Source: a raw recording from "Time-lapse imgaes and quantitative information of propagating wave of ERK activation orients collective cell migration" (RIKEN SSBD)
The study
The authors film MDCK (dog kidney epithelial) cells to ask how activity of the kinase ERK relates to collective migration. Other recordings in the collection cover a circular micropattern, myosin light chain imaging, DMSO versus an ADAM10 inhibitor, and light-driven ERK activation.

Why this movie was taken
Its specific purpose is not recorded. It shows a live confluent sheet expressing EKAREV-NLS, a nuclear FRET biosensor of ERK activity, through a 20x objective. There is one grey panel: background-subtracted FRET (YFP) channel intensity, which marks nuclei. It is not a FRET/CFP ratio; brightness mainly reflects the amount of biosensor, so ERK activity cannot be read from it. Cell borders are not labelled. No drug or stimulus is recorded. There are only four frames, 3 min apart by the archive's listed interval (0 to 9 min), with no per-frame timestamps. Scale is 0.74 µm per pixel, enlarged 2x from 1.48, so fine nuclear detail is limited. Contrast is fixed, gamma 0.8.

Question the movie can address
How are the nuclei arranged in the sheet, and do their positions, shapes or brightness change over 9 min?

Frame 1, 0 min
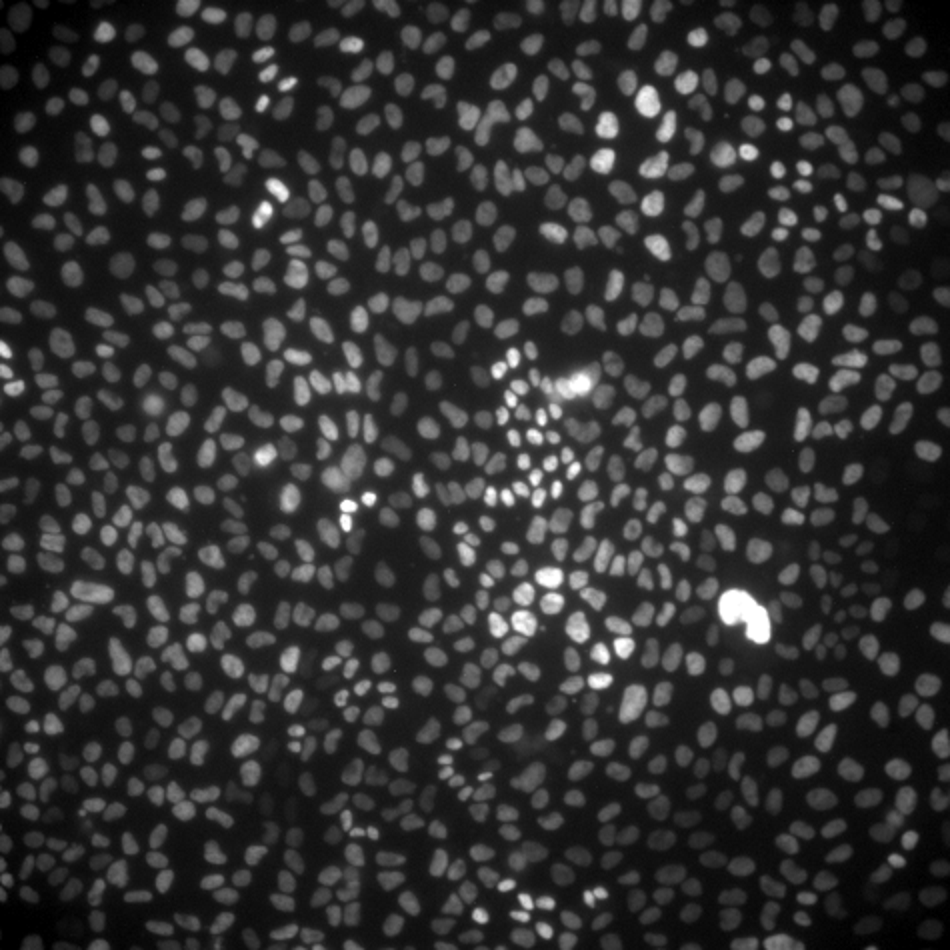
The system is a confluent MDCK sheet, a kidney epithelium whose cells are held together by junctions and stay mechanically and chemically coupled. In other work on these cells, ERK activation passes from neighbour to neighbour through EGFR ligand shedding and cell stretch, and it coordinates contraction and migration. Each nucleus carries EKAREV-NLS, whose FRET rises when ERK phosphorylates it, but this single channel mostly reports how much biosensor a cell holds. What the movie can test is whether the nuclei shift, deform or change brightness over 9 min.

At the start the sheet looks continuous, with no free edge in view. The dark spaces between nuclei are probably unlabelled cytoplasm and weakly expressing cells. Most nuclei are smooth ovals, some indented like beans, and their long axes share no obvious direction across the sheet. Density is uneven: near the centre, small, bright nuclei pack into a patch, perhaps a clone sharing high expression and small size, or a locally compressed group. Scattered large nuclei may be polyploid. Adjacent nuclei of matching brightness could be recent sisters. A few intensely bright or blurred bodies may be dying, extruding or strongly overexpressing cells; one frame cannot tell these apart.

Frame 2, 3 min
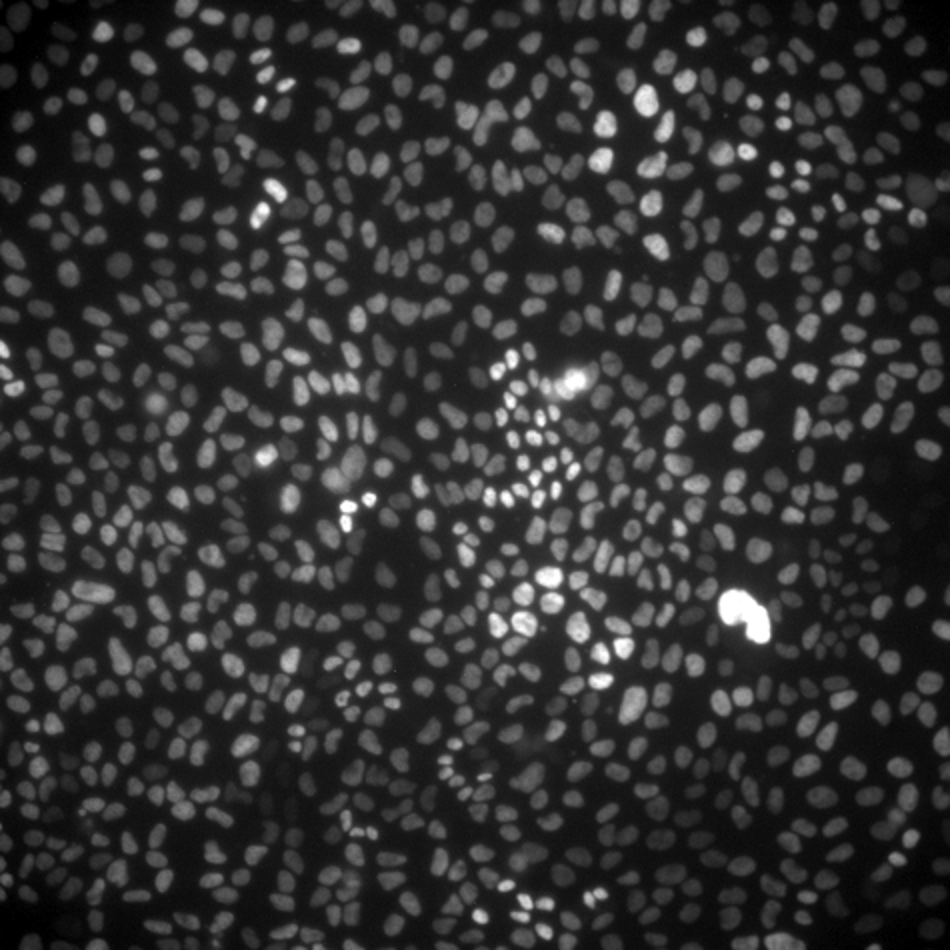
The sheet moves slightly but does not rearrange: nuclei keep the same neighbours, and most keep their outlines and brightness. Upper nuclei, including the bright large ones, slide together by roughly 1 to 2 µm to the left. The packed small-nucleus patch is not still: it shifts about 1 µm, obliquely left and downward. Nuclei toward the lower right creep a similar distance up and to the right, while those at the lower left and bottom centre move only about 0.5 µm. A simple stage shift would carry all of them equally, so this regional difference suggests slow collective drift. Junctions probably transmit the pull of crawling or contracting cells to their neighbours, although two frames cannot exclude slight field rotation or distortion.

The blurred, bright core beside the patch slides about 4 µm relative to those nuclei, partly toward them, and slips across in-focus nuclei it overlaps. A hazy, round body on the left moves about 2 µm rightward while nuclei around it hardly move. Both may lie above the sheet as dying, extruded or rounded cells, but no departure from the layer is seen. The brightest body stays put and keeps its form. No nucleus clearly divides or fragments, and the stable brightness says nothing about ERK activity.

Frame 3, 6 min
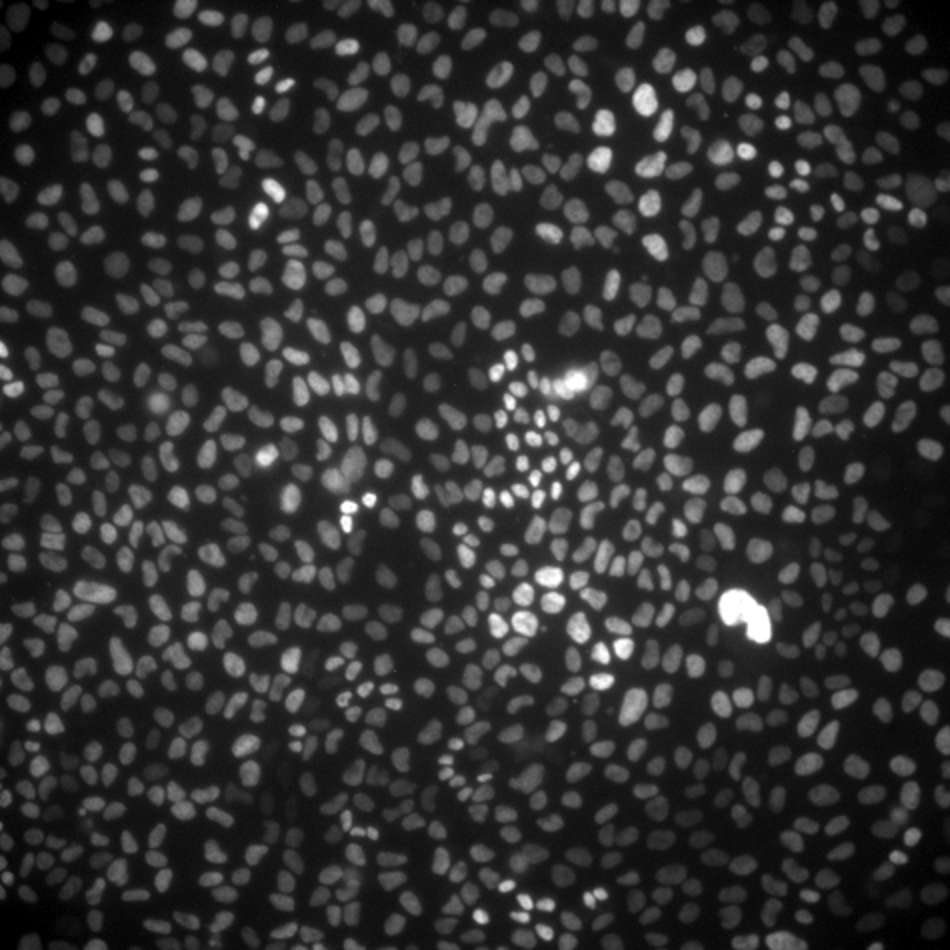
The sheet keeps sliding as a coupled layer. Upper nuclei move roughly another 1 µm the same way as before, up to 2 µm at the upper left, and lower-right nuclei creep another 1.5 to 2 µm up and rightward. The small-nucleus patch between them moves more slowly, by 0.5 to 1 µm, again obliquely left and downward. Because neighbours stay together and each region repeats its earlier direction, slow shear or partial swirling within the monolayer is now more likely than random nuclear jitter, though slight field rotation could still contribute. Cells in confluent epithelial sheets are known to move in swirl-like groups (PMC7075903, corneal epithelium), and in moving MDCK sheets cells crawl with protrusions tucked beneath the cell ahead while junctions stay intact (PMC8784505); neither protrusions nor junctions are labelled here.

The blurred, bright core beside the patch now backs away from those nuclei by about 1 µm, reversing its earlier approach. The hazy, round body on the left moves another 2 µm rightward while nuclei around it stay nearly still and those a row above drift the other way. That suits a loosely attached or rounded cell above the layer, though neither body is seen leaving it. No nucleus clearly divides or fragments, and brightness holds steady.

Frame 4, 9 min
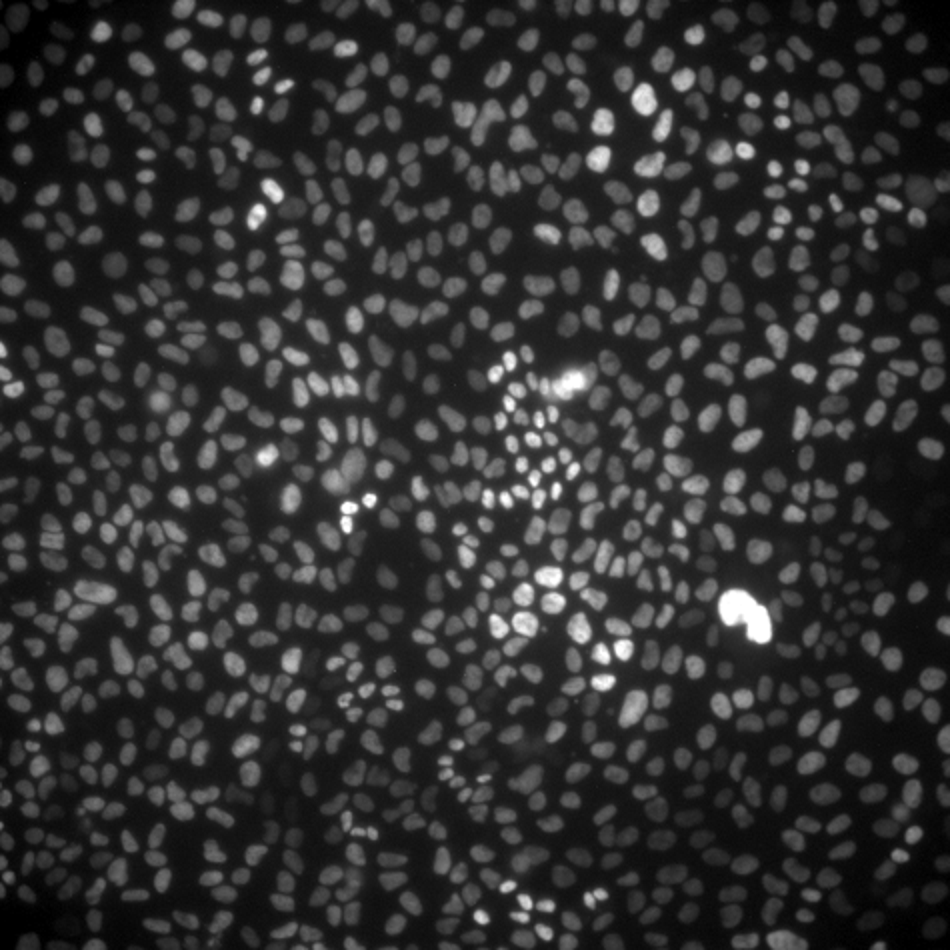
The sheet carries on its slow, coupled flow without rearranging. Upper nuclei slide another 1 to 1.5 µm leftward, the small-nucleus patch moves about 0.9 µm obliquely left and downward, and lower-right nuclei creep about 1.4 µm up and rightward. Those streams run at roughly 20 to 30 µm/h. Together the directions make a partial counterclockwise turn around the region to the right of the patch, and not simply two opposed streams. Cells at the lower left, the bottom centre and the large bright nuclei below the patch stay almost still. On the left the flow drops from over 1 µm to about 0.3 µm within a few cell widths. Rigid field rotation would not give such a sharp shear, so local tissue flow is favoured. Intact neighbourhoods suggest that junctions share the load, but borders and traction are not seen.

The blurred, bright core now shifts about 2 µm, partly back toward the patch, so it moves to and fro without steady detachment; it may be wobbling or changing shape above the layer. The hazy body on the left moves another 1.5 µm against its neighbours. No nucleus clearly divides or fragments, and shapes and brightness hold. Over 9 min the monolayer creeps but keeps its organisation, with ERK activity unread here.

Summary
MDCK cells form an epithelial sheet in which, from other work, junctions transmit force between neighbours and ERK activity can spread from cell to cell through shed EGFR ligands (PMC12377714). Here EKAREV-NLS marks the nuclei, so the movie follows nuclear position rather than junctions, traction or signalling. At 0 min the sheet is continuous, with uneven nuclear density, mixed orientations and a central patch of small, bright nuclei. From 0 to 9 min, upper nuclei slide together leftward by about 3 to 5 µm, the central patch moves about 2.5 µm obliquely left and downward, and lower-right nuclei move about 4 µm up and rightward. Nuclei at the lower left, the bottom centre and just below the patch move only about 1 µm. Neighbours stay together, so the sheet deforms gently instead of exchanging cells. Crawling and contraction, shared through junctions, probably drive this flow, although neither is labelled. Nuclear shapes and brightness stay nearly constant (median brightness falls by about 2%), and no clear division, fragmentation or completed extrusion appears.

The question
The movie answers this partly. Nuclei form a continuous but uneven layer, with small-nucleus clusters, scattered large nuclei and no shared orientation (0 min). Their positions change slightly: comparing 0 with 9 min shows regional drift that turns partly counterclockwise around the area to the right of the patch, and the 3 and 6 min frames show that it builds gradually in steady directions. Most shapes and brightness do not visibly change. Uniform stage drift cannot explain movements in different directions, and rigid rotation accounts for only about a quarter of the motion, but some field distortion remains possible. Four frames cannot establish lasting migration, and neither ERK activity nor its link to movement can be read from this channel.

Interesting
First, small, bright nuclei occur in clusters, in the central patch and in a looser group at the upper right. They could be clones with high biosensor expression and compact nuclei, or locally crowded cells. A group of equally close, small but dim nuclei beside the brightest body shows that small size does not require high expression. The clustering is clear; its cause is uncertain. Lineage labelling, DNA staining and a border marker would separate these options.

Second, a hazy, round body on the left moves by about 5 µm over 9 min, while nuclei a row above it drift the other way and those beside it barely move. It may be a cell loosely attached above the sheet, or one rounded up in place, for instance in mitosis, with the biosensor spread through its cytoplasm. The movement is fairly certain, the interpretation low to moderate. Longer filming and z-stacks with DNA and death markers would test it.

Third, on the left side an upper stream that slides 4 to 6 µm borders cells that move about 1 µm, with the drop spread over only a few cell widths, yet neighbours are kept. The packed patch flows too, so crowding alone does not stop movement there. Such a shear line could mark a difference in crawling direction, adhesion or tension. Confidence is moderate for the shear and low for its cause. Longer tracking with traction and density maps, across many fields, would tell.

